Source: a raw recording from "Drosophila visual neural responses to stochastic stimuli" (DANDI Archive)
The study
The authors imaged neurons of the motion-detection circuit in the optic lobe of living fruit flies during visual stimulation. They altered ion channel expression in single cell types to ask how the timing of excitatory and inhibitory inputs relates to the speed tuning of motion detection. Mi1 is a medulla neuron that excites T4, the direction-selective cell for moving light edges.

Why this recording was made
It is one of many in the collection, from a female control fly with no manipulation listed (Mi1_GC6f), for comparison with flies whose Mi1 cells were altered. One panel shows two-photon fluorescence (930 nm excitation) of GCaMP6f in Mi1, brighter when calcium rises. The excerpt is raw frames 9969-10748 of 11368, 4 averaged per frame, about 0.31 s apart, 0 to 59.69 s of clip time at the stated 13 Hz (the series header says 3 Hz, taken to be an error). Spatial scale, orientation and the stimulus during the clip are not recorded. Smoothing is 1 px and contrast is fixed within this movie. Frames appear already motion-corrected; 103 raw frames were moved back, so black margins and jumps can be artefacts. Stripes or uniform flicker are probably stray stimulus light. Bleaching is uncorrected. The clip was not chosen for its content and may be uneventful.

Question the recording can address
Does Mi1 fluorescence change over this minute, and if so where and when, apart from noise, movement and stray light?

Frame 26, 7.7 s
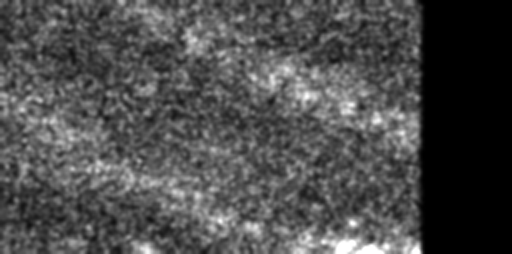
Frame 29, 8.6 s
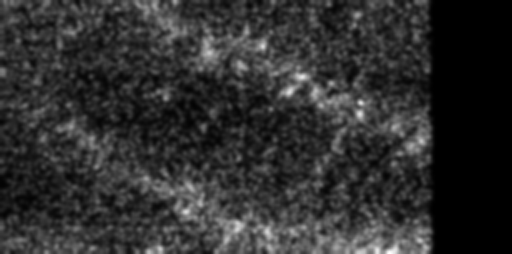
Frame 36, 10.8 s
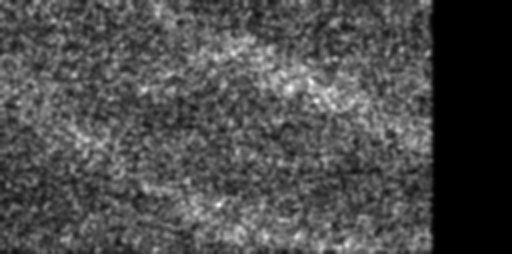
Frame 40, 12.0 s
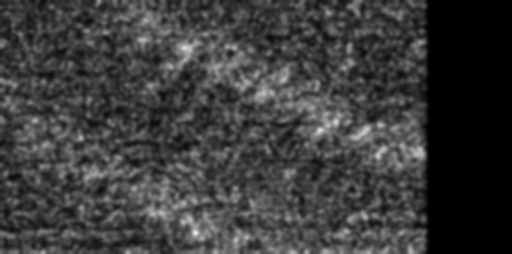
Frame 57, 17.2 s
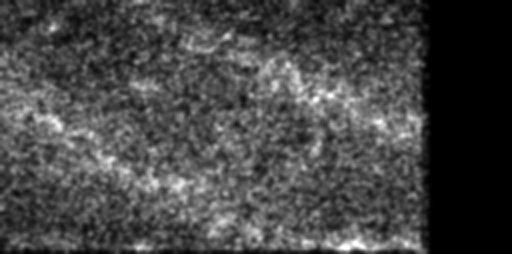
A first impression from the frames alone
Mi1 calcium rises in the lower layer each time the striped stimulus period ends. Seen: the lower layer brightens for about a second at all five stripe endings, roughly 30 to 100% above its earlier level and measured against haze on the same lines. It shows no comparable sustained rise when stripes begin. At 47.4 s it stays bright while its detail blurs. Known: Mi1 depolarises to brightening. Inference: the stripe ending contains a step or pattern change that excites many columns. Another control fly in this collection rose at stripe onset, so the effective step differs between flies or stimulus versions, and nothing in the background explains this.

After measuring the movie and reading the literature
Fly visual neurons respond when flickering light begins
In one fly, calcium in one arbor layer of its Mi1 neurons rose for about a second at all five moments when striped stray light gave way to fluctuating light, which is most simply, but not provably without the stimulus file, a response to the stimulus starting.

Not testable here: the stimulus file, raw 13 Hz traces, the rest of the recording, receptive fields and a calcium-insensitive marker were unavailable, so the cause of the rise is inferred.

What is seen: in this control fly the lower Mi1 layer brightens at 5 of 5 stripe endings, by +12, +37, +22, +11 and +45% over 1.3 s, after registration and subtraction of background on the same scan lines. Peaks stand 3.9 to 10 SD above the preceding block. Random event sets match this in 0.02% of draws. Four of five stripe onsets show no rise; the exception, +21%, follows bright haze.

Limits: 5 of 50 bin-by-ending values fell, all on the right, so the whole length does not respond each time. The 7 s rise began 1.4 s early. The upper layer averages +8%.

Could the data handling have produced it? Averaging four frames blurs timing to about 0.3 s and hides faster luminance changes, but does not create rises locked to five endings. Display clipping is negligible: no zero pixels in the tested field and at most 0.24% saturated pixels in any frame before 52 s. The excerpt holds only five endings. Registration quality does correlate with the layer signal (r 0.56) but differs little at endings, and shifts do not predict the signal. Two-photon optical sectioning could hide small depth changes; the weakly changing upper layer argues against a large one.

Meaning: stray light is steady in the striped blocks (SD 5) and fluctuating between them (SD 18) at nearly the same mean. The stripes fit a projector carrier near 180 Hz at steady grey. I infer that a stripe ending is the start of the stochastic stimulus. Ending frames exceed later frames at the same haze, so Mi1 appears to respond most to the first fluctuations after rest. A Mi1 transient at light onset is already published (PMC13211874).

Elsewhere, both layers rise at 5/5 endings in eagDN and nAChR RNAi flies, and one layer at 4/4 in the GluCl RNAi fly, whose other layer rises at 1/4. The only other readable control, 15983121, has one layer rising at 2/6 endings and at 5/5 onsets. The claim therefore covers this fly, not control Mi1 cells in general.

The source paper could not be opened. The observation stands; its interest is modest, because it probably shows a visual neuron responding when its stimulus begins.

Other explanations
1. A fixed bright step at each ending (first reader): about 0.1. For: haze rises at 5 of 5 endings, +1 to +12%. Against: luminance sequences differ between gaps (correlations -0.19 to 0.36), and the layer exceeds later frames at matched haze.

2. Movement, focus or registration: about 0.08. For: layer signal correlates with registration quality outside endings (r 0.56), and shifts are a little larger at endings (4.3 versus 3.0 px in x). Against: quality is only slightly higher at endings (0.846 versus 0.829), signal does not follow shift (r 0 to -0.16), and the upper layer in the same frames changes much less. The r of 0.56 is also expected if a brighter layer registers better; the two were not separated.

3. Stray light leaking into the measure: under 0.05. Same-line subtraction and off-layer controls argue against it.

4. Release from a real very fast flicker: about 0.05. Same pixels predicted; needs the stimulus file.

5. Chance: about 0.0002 by random event sets.

Opposite signs between flies and layers may come from columns viewing different parts of the screen, or different stimulus versions. Neither was tested.

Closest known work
Nearest paper opened: PMC13211874 (passages). GCaMP6f in Mi1 rises transiently at full-field light onset, then falls to a plateau. Same: cell, indicator, transient onset response. Differs: light flashes, not grey-to-fluctuating light. Left as new: only that the response occurs at such a transition, and is stronger in one layer of one fly.

PMC11450186 (opened at passages): 4 s of full-field intermediate brightness before white noise, with a DLP projector; same kind of protocol. The genotypes in the passages read were Tm1, Tm9 and T4/T5, not Mi1. It cites Matulis et al. 2020 (PMC7003801) on temporal contrast adaptation in these circuits, which could not be opened: a lead only.

PMC6079023 (not opened; abstract): Mi1 calcium falls in layers 8-10 when L1 is activated; a different question.

PMC9474608 (source): could not be opened.

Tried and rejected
A bright-minus-dark trace mixing both layers blurred the effect. A row-haze histogram did not show discrete luminance levels. No common luminance sequence was found across gaps. Automatic stripe timing mis-set edges in several other movies; edges were then hand-set to the nearest few tenths of a second after the traces had been seen, so those percentages are approximate. A linear haze model left 9-28 units unexplained at each ending (residual SD 6.5), but it also under-predicted the 52 s flash, so it is weak evidence alone; haze matching was added.

